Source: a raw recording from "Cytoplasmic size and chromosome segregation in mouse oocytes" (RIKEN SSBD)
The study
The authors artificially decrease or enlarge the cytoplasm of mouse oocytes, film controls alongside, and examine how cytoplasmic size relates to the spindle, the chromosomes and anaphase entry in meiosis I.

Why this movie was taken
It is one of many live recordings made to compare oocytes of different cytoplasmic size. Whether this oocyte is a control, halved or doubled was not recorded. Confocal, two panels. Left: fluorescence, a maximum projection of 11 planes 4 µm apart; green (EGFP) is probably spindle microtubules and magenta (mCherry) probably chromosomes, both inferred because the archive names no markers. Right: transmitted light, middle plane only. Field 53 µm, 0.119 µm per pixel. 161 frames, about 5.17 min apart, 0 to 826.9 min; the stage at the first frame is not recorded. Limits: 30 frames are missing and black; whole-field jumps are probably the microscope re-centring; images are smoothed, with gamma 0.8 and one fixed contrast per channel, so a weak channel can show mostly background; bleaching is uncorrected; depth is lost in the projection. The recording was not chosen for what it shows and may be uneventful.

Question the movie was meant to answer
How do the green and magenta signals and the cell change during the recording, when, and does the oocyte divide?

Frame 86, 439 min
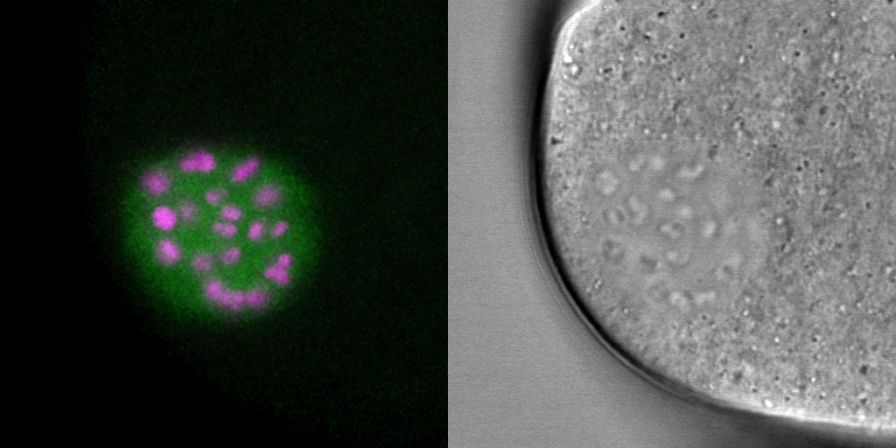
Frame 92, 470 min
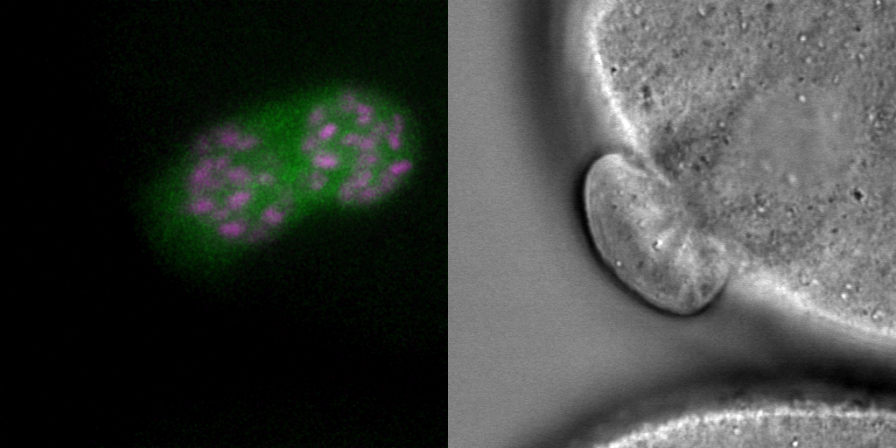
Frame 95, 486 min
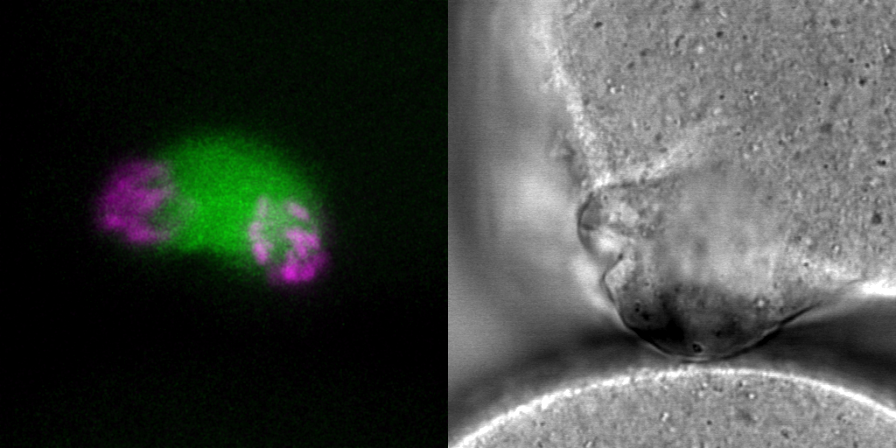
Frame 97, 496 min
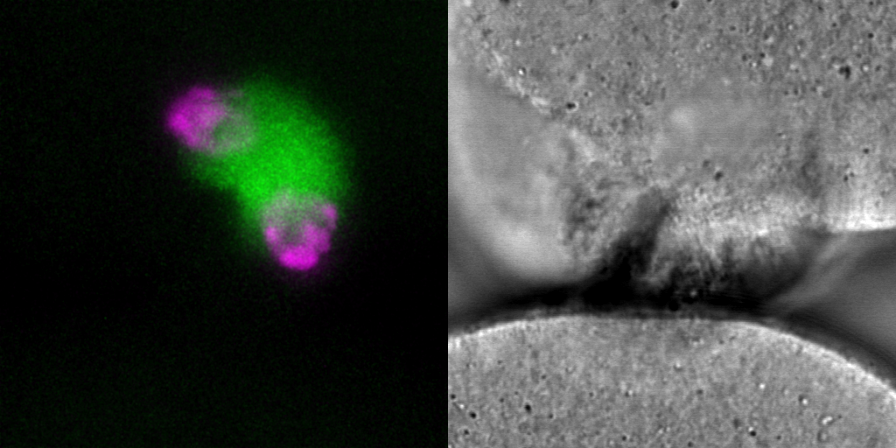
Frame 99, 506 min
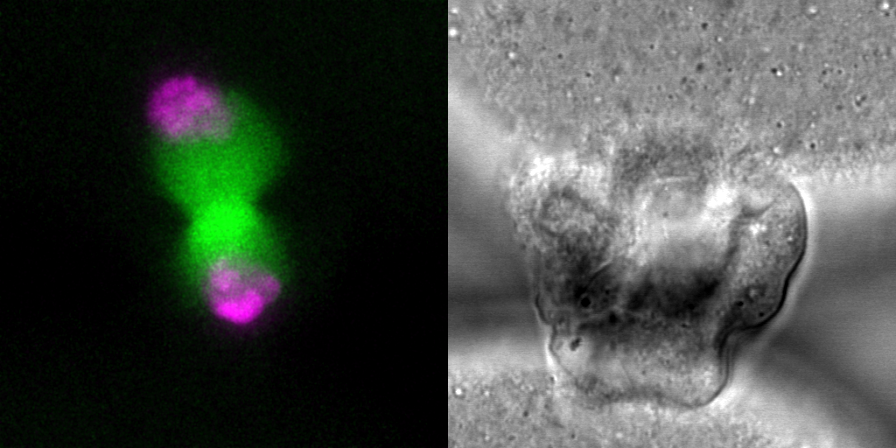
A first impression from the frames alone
Anaphase I spindle seems to lie nearly parallel to the cortex, raises two bulges in turn, then swings so that the second bulge becomes the polar body. Seen: at 470 min a discrete lobe stands beside one chromosome set. By 486 min a second bulge lies near the other set. At 496 min the axis has turned and a cleft lies on the concave side of the bowed midzone. By 506 min the set that was away from the first lobe sits inside the growing protrusion. Established: parallel mouse meiosis II spindles can induce two bulges and then rotate, while meiosis I spindles usually enter anaphase more perpendicular to the cortex. Inference: polar-body identity was settled during anaphase by competition between two chromatin-induced cortical domains and one-sided furrowing. Whole-cell rolling or blebbing could imitate this.

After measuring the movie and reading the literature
Two bulges form, one becomes the polar body
As this mouse egg cell makes its first unequal division, the surface probably bulges at two places near the separating chromosome sets, and the spindle then turns so that the set first seen deeper inside ends up in the polar body; bulges and turning occur in all three dividing cells examined, but this switch in only one.

The decisive tests, a z-stack angle, a fixed cortical landmark and an actin or Rho reporter, cannot be run on these projected files, so cause is untested. The switch described below also came out negative in both other dividing cells.

Mouse oocytes discard half their chromosomes into a small polar body. In meiosis II a parallel spindle raises two bulges, a one-sided furrow cuts between them, the spindle turns and one bulge wins (PMC8448345). In meiosis I most spindles enter anaphase end-on (PMC6168559).

Here the spindle starts obliquely: 12-17° from the edge at frame 91 and 7-11° at 94-95, but uncertain at 92-93, 11-54° by method. A lobe stands beside set A at 92-93; at 94-95 a sharp bulge lies under set B while blurred blobs remain by A. The axis turns from 14° (frame 95) to 50° (97) and 74° (99) while separation stays 17-23 µm. A is nearer the edge through frame 95 and B from 97, in that order at all five thresholds, although the gap at 97 shrinks to about 1 µm at the strictest. The midzone bows to the same side throughout, so the labels did not swap over missing frame 96. B enters the polar body.

Bulging and turning occur in 3 of 3 dividing oocytes. L13 starts 1-7° from the cortex tangent with two shoulders, then reaches 52° one frame later. L19 goes from 27° to 88°, and its small second lobe persists as a ball. L24 does not divide in the frames viewed. The switch of leading set occurs in 1 of 3: L13 starts level, L19 has its winner ahead from the start.

Could projection or display have made this? Projection can distort depth and tilt, and refocusing of the single transmitted-light plane could turn one wide lobe into two. It is unlikely to produce a sustained turn at near-constant separation, or L13's 45° change relative to its own cortex. Out-of-plane rolling may contribute; landmark attempts were inconclusive and partly favour some rolling.

Competition between chromatin-induced domains is an analogy with meiosis II. Anchoring of one pole with actin-driven migration, described for non-perpendicular meiosis I spindles, explains much of it, and contact with a neighbour might explain the switch. The record's abstract is silent; the paper was not found. What I did not find in print is two bulges in meiosis I and the switch. I rate this a new case of a known kind.

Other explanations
1. Whole-cell rolling and re-centring as whole cause (10-15%; likely contributes). Against: edge order of A and B reverses at all five thresholds; L13 angle is relative to its own cortex. For: field jumps at 91-94; a magenta speck in L13 roughly co-rotates with the axis at 118-120 (+30° vs +34°), not afterwards; out-of-plane roll not excluded.
2. One wide lobe seen in different planes, main movie (about 20%). Against: two seen together at 94-95; L13 outline has two shoulders. For: re-focusing between frames.
3. Non-specific blebbing (about 15%). For: other blebs around polar bodies, small ball in L19. Against: bulges adjoin the anaphase spindle in all three.
4. One pole anchored and driven out by cytoplasmic actin, bulges being a consequence (PMC6168559; about 35%, overlaps the best explanation). Not separable without actin.
5. Neighbour contact steers the turn in the main movie (possible, untested). L13 and L19 turn with no neighbour touching the bulges, but neither shows the switch, so contact may explain the switch.

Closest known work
Nearest: PMC6168559 (passages read), mouse meiosis I. Same: non-perpendicular anaphase I spindles near the cortex (midzone 7.1 µm away), early one-sided furrow, and when one pole becomes anchored, migration, protrusion and asymmetric division (n = 13; Fig. 8f by caption). Its introduction cites an earlier report of a parallel meiosis I spindle turning 90° after anaphase. Differs: most of its spindles were perpendicular; passages read describe two protrusions only for meiosis II.
PMC8448345 (passages read): meiosis II; cleft, two protrusions, rotation, loser collapses, stochastic choice. Same sequence, other division.
PMC3179692 (passages read): meiosis II; cap protrusion and unilateral furrow rotate the spindle.
PMC3690527 (passages read): two Cdc42 protrusions in anaphase II, a distinct cap in anaphase I; first polar body can form with Cdc42 inhibited.
PMC7341875 (opened, no matching text).
Left as new: two bulges in meiosis I (3 of 3 here) and a switch of the leading set (1 of 3).

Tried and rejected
Texture tracking for cell roll: undecided. Circle fits, main movie: radius 34 to 27 µm between frames and poor at 92-93, so edge distance preferred; L13/L19 fits after protrusion also poor (residual 2.6-4.2 µm), so their late angles are rough. Green haze to show both lobes: neighbour signal merges from 95-97. Magenta speck as landmark, L13: mixed. Threshold sensitivity: order stable, magnitude not. Generality of the switch: came out against, 0 of 2 others. Cytoplasmic size: conditions not recorded, not testable.

